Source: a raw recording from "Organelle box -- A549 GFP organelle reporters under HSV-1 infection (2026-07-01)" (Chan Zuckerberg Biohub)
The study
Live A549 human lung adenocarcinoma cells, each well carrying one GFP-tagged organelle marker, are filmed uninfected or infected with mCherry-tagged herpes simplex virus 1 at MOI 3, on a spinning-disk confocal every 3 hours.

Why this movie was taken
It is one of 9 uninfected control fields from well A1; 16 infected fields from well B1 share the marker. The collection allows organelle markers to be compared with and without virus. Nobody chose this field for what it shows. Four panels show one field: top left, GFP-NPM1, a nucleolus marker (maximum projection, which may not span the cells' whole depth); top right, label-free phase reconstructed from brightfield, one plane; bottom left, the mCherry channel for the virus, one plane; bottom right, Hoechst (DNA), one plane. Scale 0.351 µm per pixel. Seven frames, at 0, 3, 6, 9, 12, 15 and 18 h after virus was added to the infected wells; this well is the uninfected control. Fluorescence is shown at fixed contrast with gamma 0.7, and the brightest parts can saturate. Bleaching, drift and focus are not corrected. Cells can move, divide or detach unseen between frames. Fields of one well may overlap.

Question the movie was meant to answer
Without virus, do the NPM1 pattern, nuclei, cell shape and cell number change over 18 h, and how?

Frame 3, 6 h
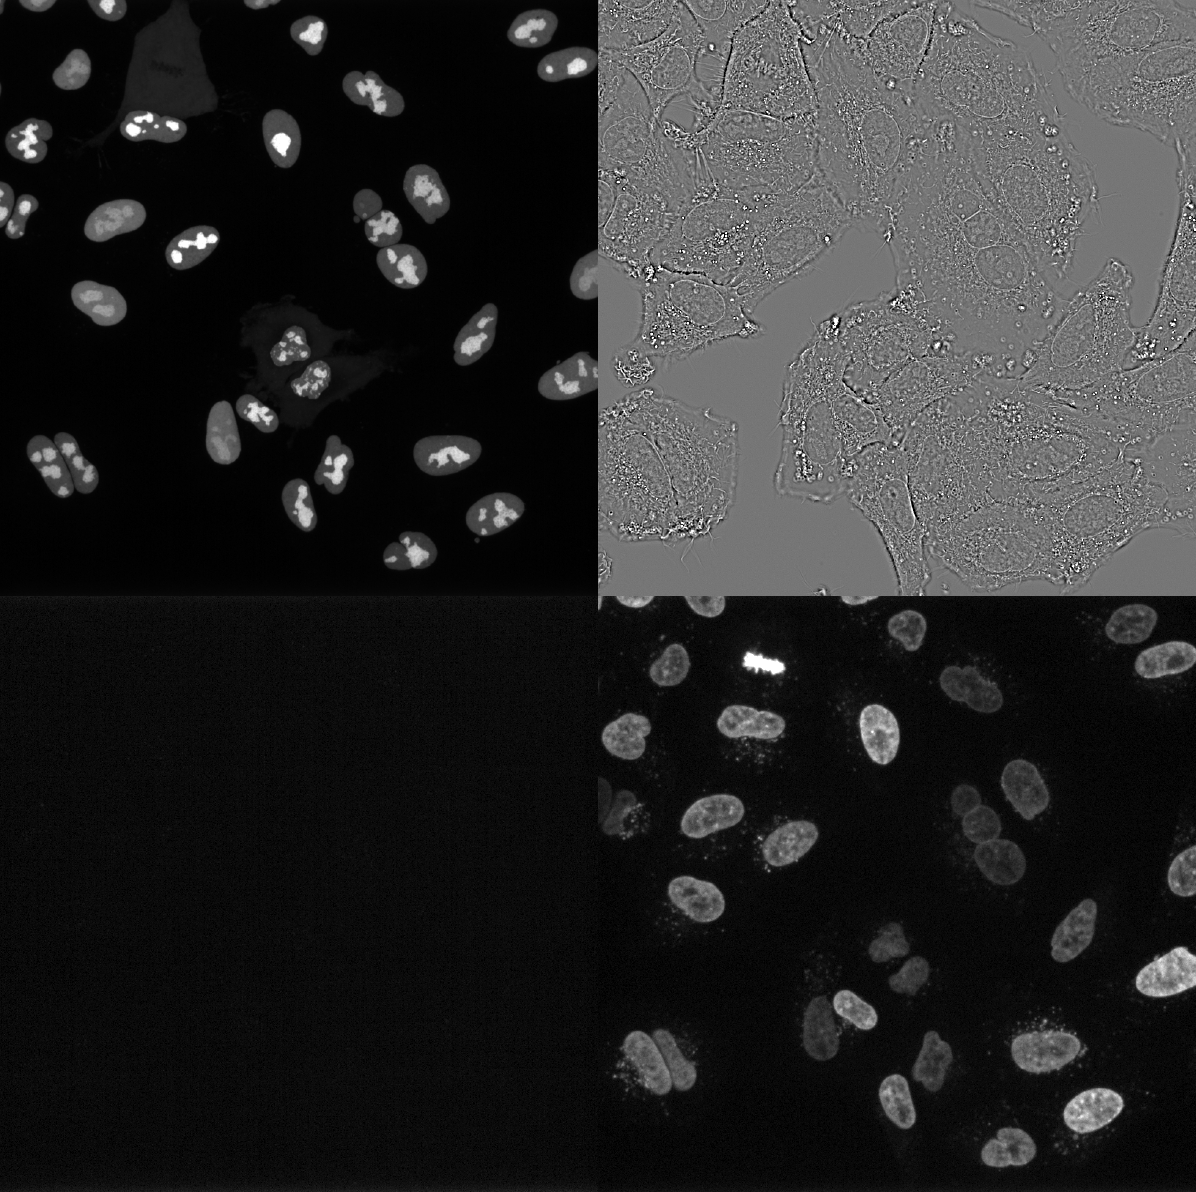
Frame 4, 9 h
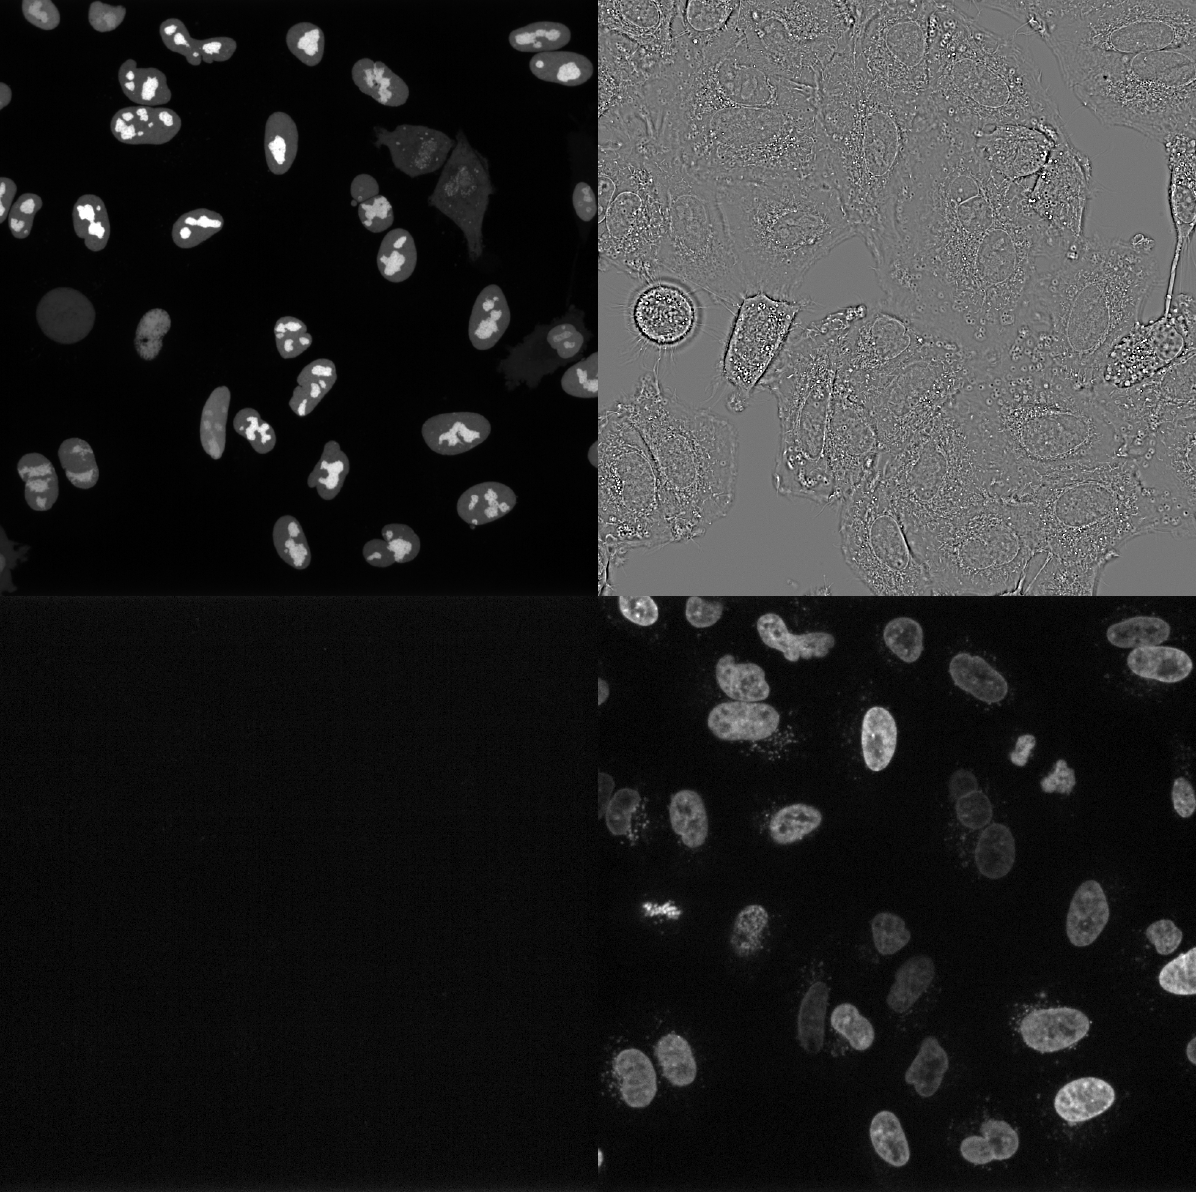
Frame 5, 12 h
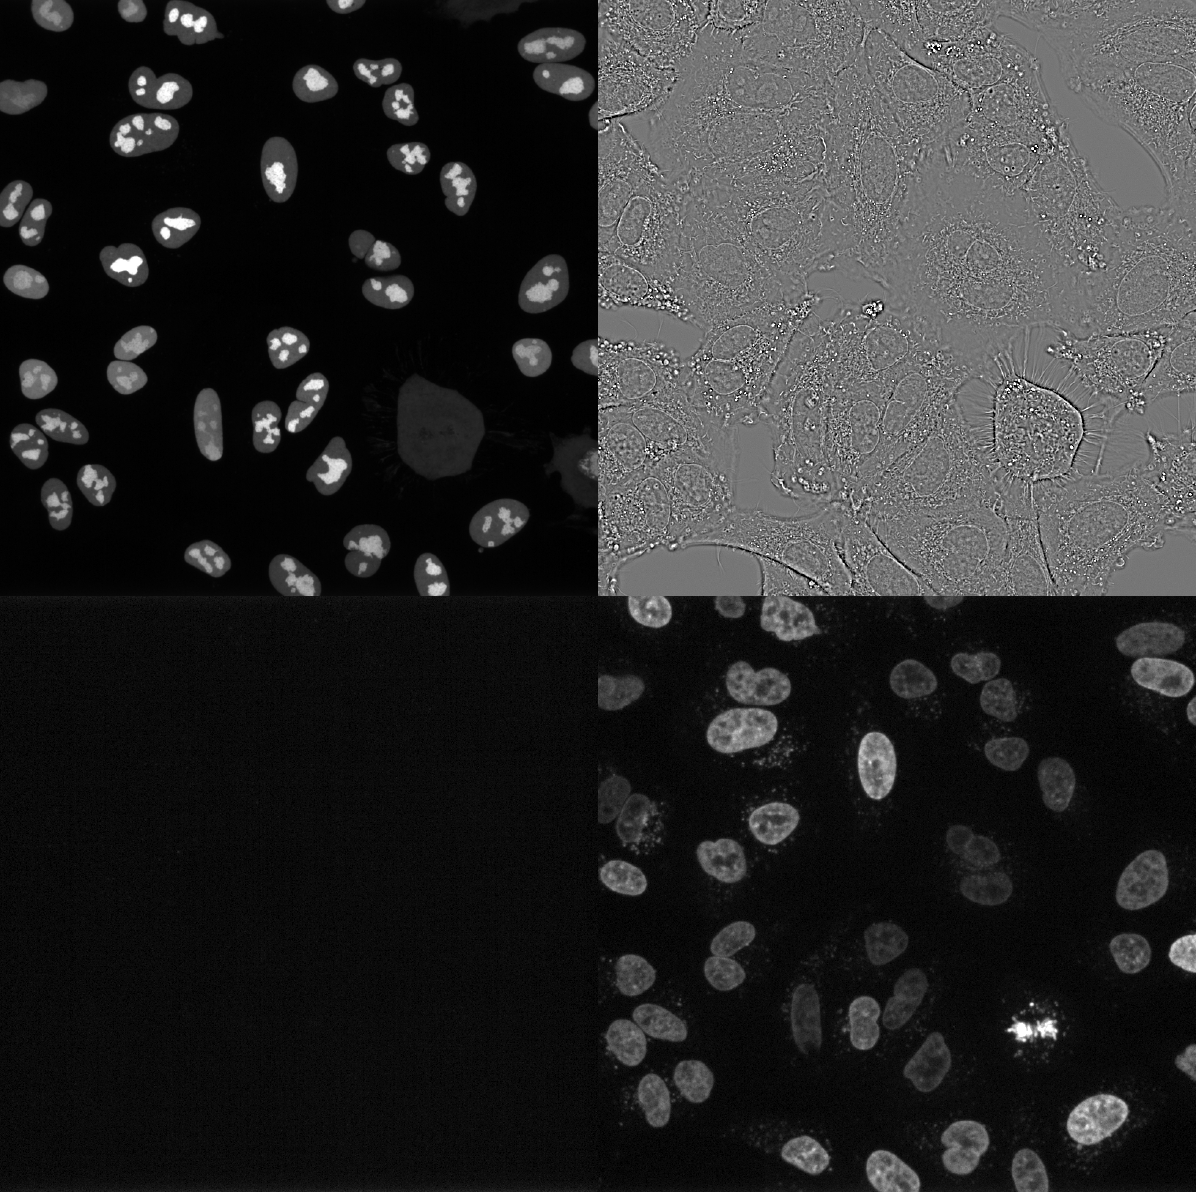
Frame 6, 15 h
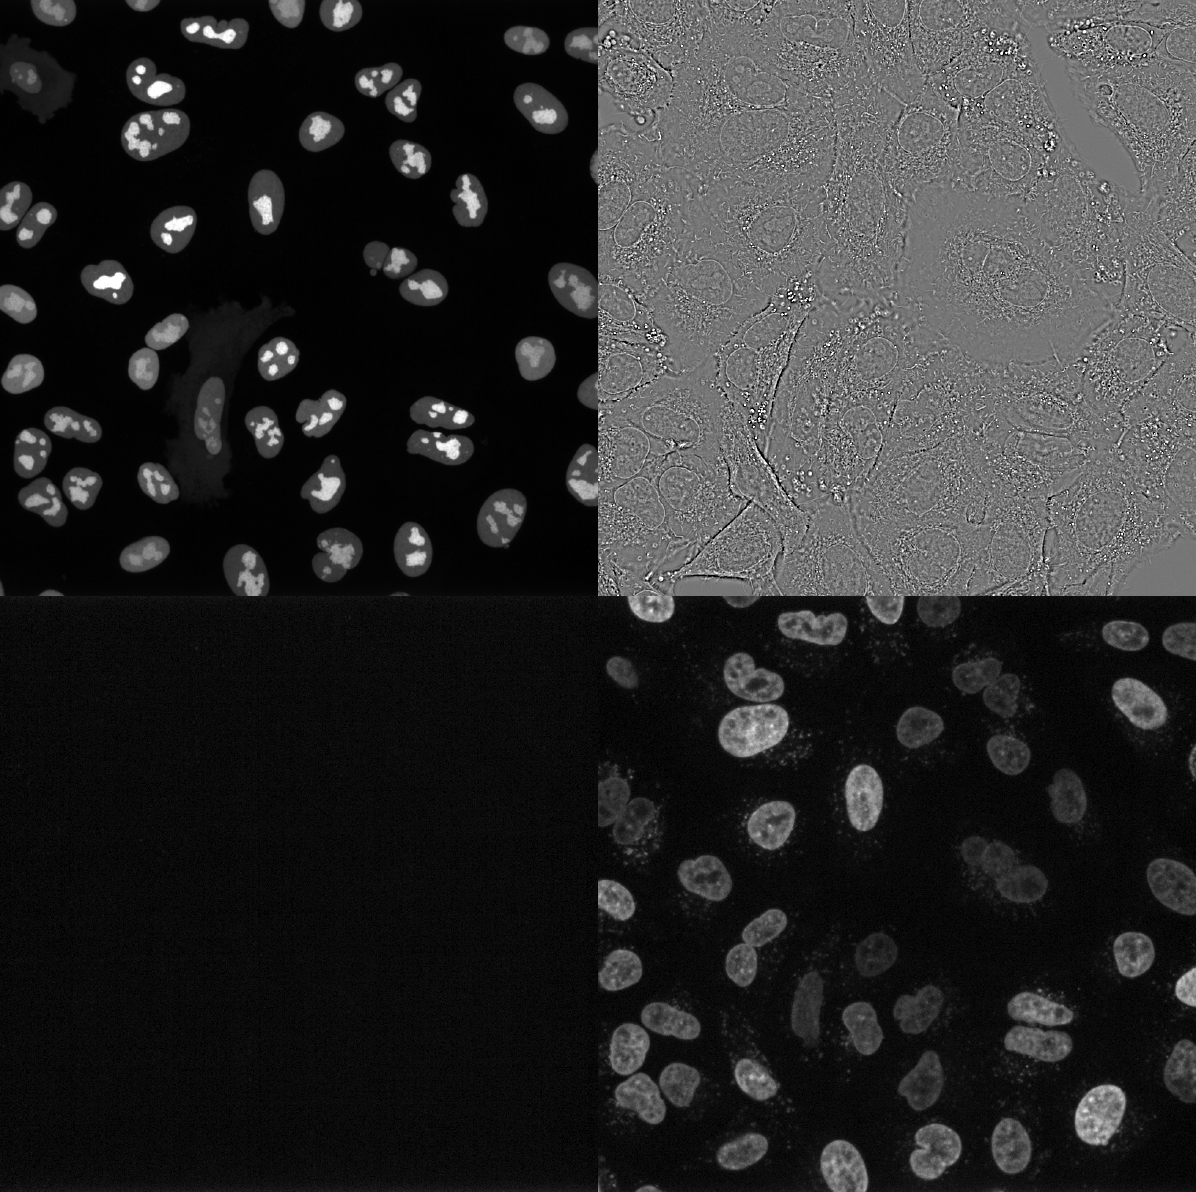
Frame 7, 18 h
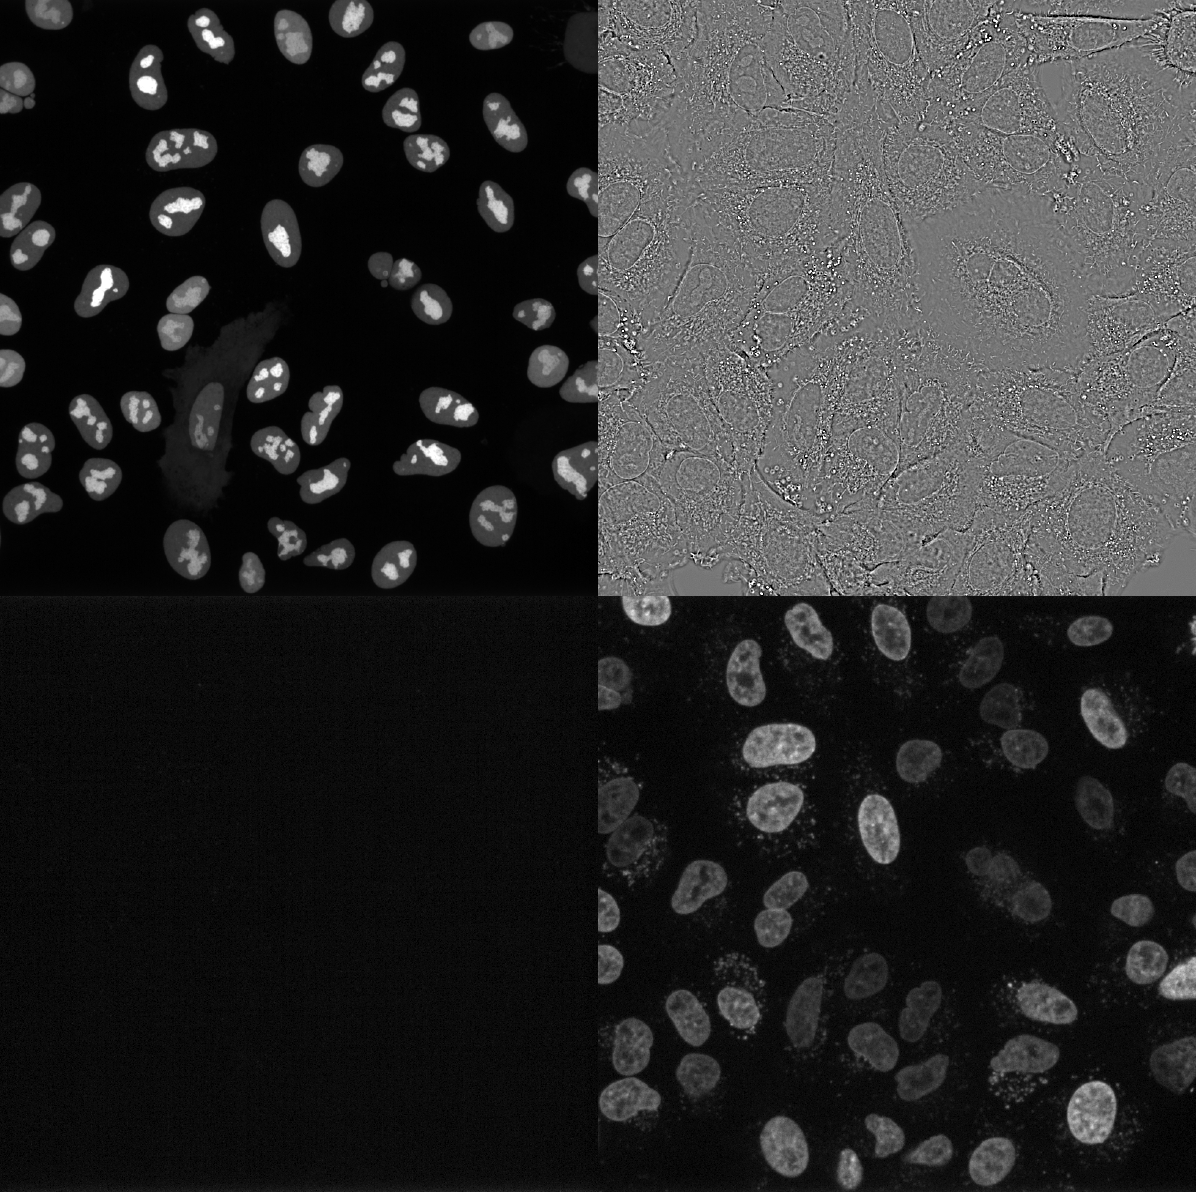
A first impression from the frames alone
A non-mitotic cell acquires lasting cytoplasmic NPM1 while its small nucleolar bodies become more visible. Seen: at 15 and 18 h GFP-NPM1 fills the whole elongated cytoplasm around one uncondensed nucleus of unchanged size. Nuclear NPM1 is about a third lower than at 12 h, and the cytoplasmic signal rises further at 18 h. Small nucleolar bodies stand out better once the nucleoplasm dims. Every other interphase cell that shows cytoplasmic NPM1 fits recent mitotic exit and clears it by the next frame; this cell does not. Known: ruptured nuclei usually regain import-dependent proteins over tens of minutes to hours, and nucleolar NPM1 exchanges with the nucleoplasm. Inference: repeated envelope leakage, altered import or export, or failed mitosis with re-import in progress. A soluble pool that leaks while bound NPM1 stays in nucleoli would explain the unmasking. This happened without virus, so cytoplasmic NPM1 in a single infected cell cannot by itself be attributed to HSV-1.

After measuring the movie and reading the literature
Uninfected nucleus leaks NPM1, probably through torn envelope
In one uninfected lung cancer cell that shows no sign of dividing, a normally nuclear protein spreads through the whole cytoplasm in two frames 3 hours apart, starting in the frame where the nucleus shows a DNA-poor bulge, which suggests but does not prove that its envelope tore.

First, what cannot be tested: there is no rupture marker, second nuclear cargo, DNA stack or frame between 12 and 15 h. Envelope rupture is an inference about one cell.

Seen: in 1 cell, NPM1 enters the cytoplasm between 12 and 15 h and is still there, at a higher level, at 18 h. Nucleoplasm falls 34% and then 13%; neighbours without this cell stay within x0.92-1.07 and x0.89-1.05, so the second fall alone is only marginal. The perinuclear ring rises from 0.0018 to 0.0245 and 0.0342. Area stays at 214-224 µm² with one uncondensed nucleus. Of 14 cytoplasm-positive nuclei in four uninfected fields that could be linked to the next frame, only this one stays above threshold; one abnormal multilobed cell comes close (0.0098). The 'unmasking' of nucleolar bodies is relative: their ratio to nucleoplasm rises from 1.62 to 2.08, but their own signal drops about 28%.

The first reader missed a constricted, DNA-poor, GFP-filled protrusion at 15 h only (17.7 µm², Hoechst 0.31 of the body), with a faint GFP patch outside that pole at 15 and 18 h. With prior elongation it favours rupture, about 70%. Three results speak against certainty: 11 of 14 DNA-poor protrusions in these fields do not leak, the protrusion is gone when the cytoplasm is brightest, and the pole was Hoechst-poor before the leak. Altered transport (about 17%) and missed abnormal mitosis (about 9%) remain. Against mitosis, a normal early-G1 pair is at background one frame later, while this cell rises.

Could the data format have made it? GFP is a maximum projection and Hoechst one plane, so the protrusion could be a lobe outside the DNA plane, and integrals or nucleolar ratios are not true amounts. Projection cannot produce the simultaneous nuclear loss and whole-cell cytoplasmic gain. Three-hour sampling can hide mitosis, repair and re-rupture.

The control cell shows that a single cell with cytoplasmic NPM1 is not by itself evidence of virus. Infected fields were viewed in 2 of 16 and not counted, so no comparison of rates is claimed.

The record has no paper. The nearest opened paper, PMC13761373, already shows blebs, repeated rupture and bleb reabsorption with NLS-GFP. What is left is one further case with GFP-NPM1 in an uninfected A549 cell.

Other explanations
1. Altered import/export or stress release with intact envelope (about 17%). For: weak nucleolar enrichment from 0 h (ratio 1.5); leak outlasts the protrusion; 11 of 14 DNA-poor protrusions do not leak. Against: abrupt onset in the same frame as the protrusion. Needs a second cargo.
2. Missed mitosis with slippage or failed cytokinesis between 12 and 15 h (about 9%). For: 3 h is long enough; early-G1 pair at 6 h has ring/nucleus 0.16-0.20, as here. Against: both of that pair are at 0.0018 by the next frame, while this cell rises; area, axis and nucleolar layout persist. An abnormal dividing cell in field_A_1_4 stays faintly positive over two frames, which keeps this rival alive.
3. Early death (about 2%). Against: flat, uncondensed at 18 h. Later fate unseen.
4. Overlapping cell (about 1%). Against: nuclear signal falls at the same time; no second nucleus in the footprint.
5. Bleaching, focus or display (below 1%). Against: neighbours x0.92-1.07.

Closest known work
Nearest: PMC13761373 (opened, passages): NLS-GFP time lapse in MEF and HT1080; blebs usually form first and lead to repeated ruptures; membrane repair about 10-15 min; about half of blebs are reabsorbed. Same: bleb with nuclear leakage in interphase, bleb later gone. Differs: cells, reporter, dense imaging. Left as new here: only the A549 / GFP-NPM1 case.
- PMC4962089 (opened, passages): lamin A/C-knockout MEFs, mean recovery half-time 54 ± 44 min, fast (13 min) and slow (67 ± 43 min) groups. Same: lasting nuclear loss. Differs: lamin-deficient, NLS cargo. These times make a still-rising cytoplasm at 18 h unusual for a single early repaired rupture (inference).
- PMC7529418 (opened, passages): review; spontaneous rupture in osteosarcoma (about 8% of cells) and HeLa cells, citing Vargas 2012, not opened.
- PMC12669966 (opened, passages): DNA-poor blebs; rupture propensity differs by cell line, and blebs in some lines do not rupture, as 11 of 14 here do not leak. No A549 match.
- PMC8657813 (opened, passages): HT1080 rupture and repair.
- PMC11312075 (abstract only): NPM1 shuttling and stress release; the intact-envelope rival.
No paper found with GFP-NPM1 leaking in unperturbed A549 cells.

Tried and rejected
- DNA-poor protrusion as a sufficient sign of rupture: rejected, 11 of 14 do not leak.
- Hoechst-poor tip alone: rejected, common, and present here at 12 h before any leak.
- GFP mass balance: rejected, gain exceeds loss in a maximum projection.
- 'Every other cell clears by the next frame': 12 of 13 near links clear fully, 1 is at 0.0098; 6 further links exceed 20 px and cannot be used.
- Other single-nucleus cells with faint cytoplasm (field_A_1_6 at 9 h; main top left at 15 h): near the edge, fitting daughters with an unseen sister; unresolved.
- field_A_1_0 cell at 15 h: a metaphase plate is in that area at 9 h, so division related.
- First 9 h segmentation failed, redone; its 6 h cytoplasm value belongs to the neighbouring pair. One background box in a check includes a nucleus at 15 h and was not used.

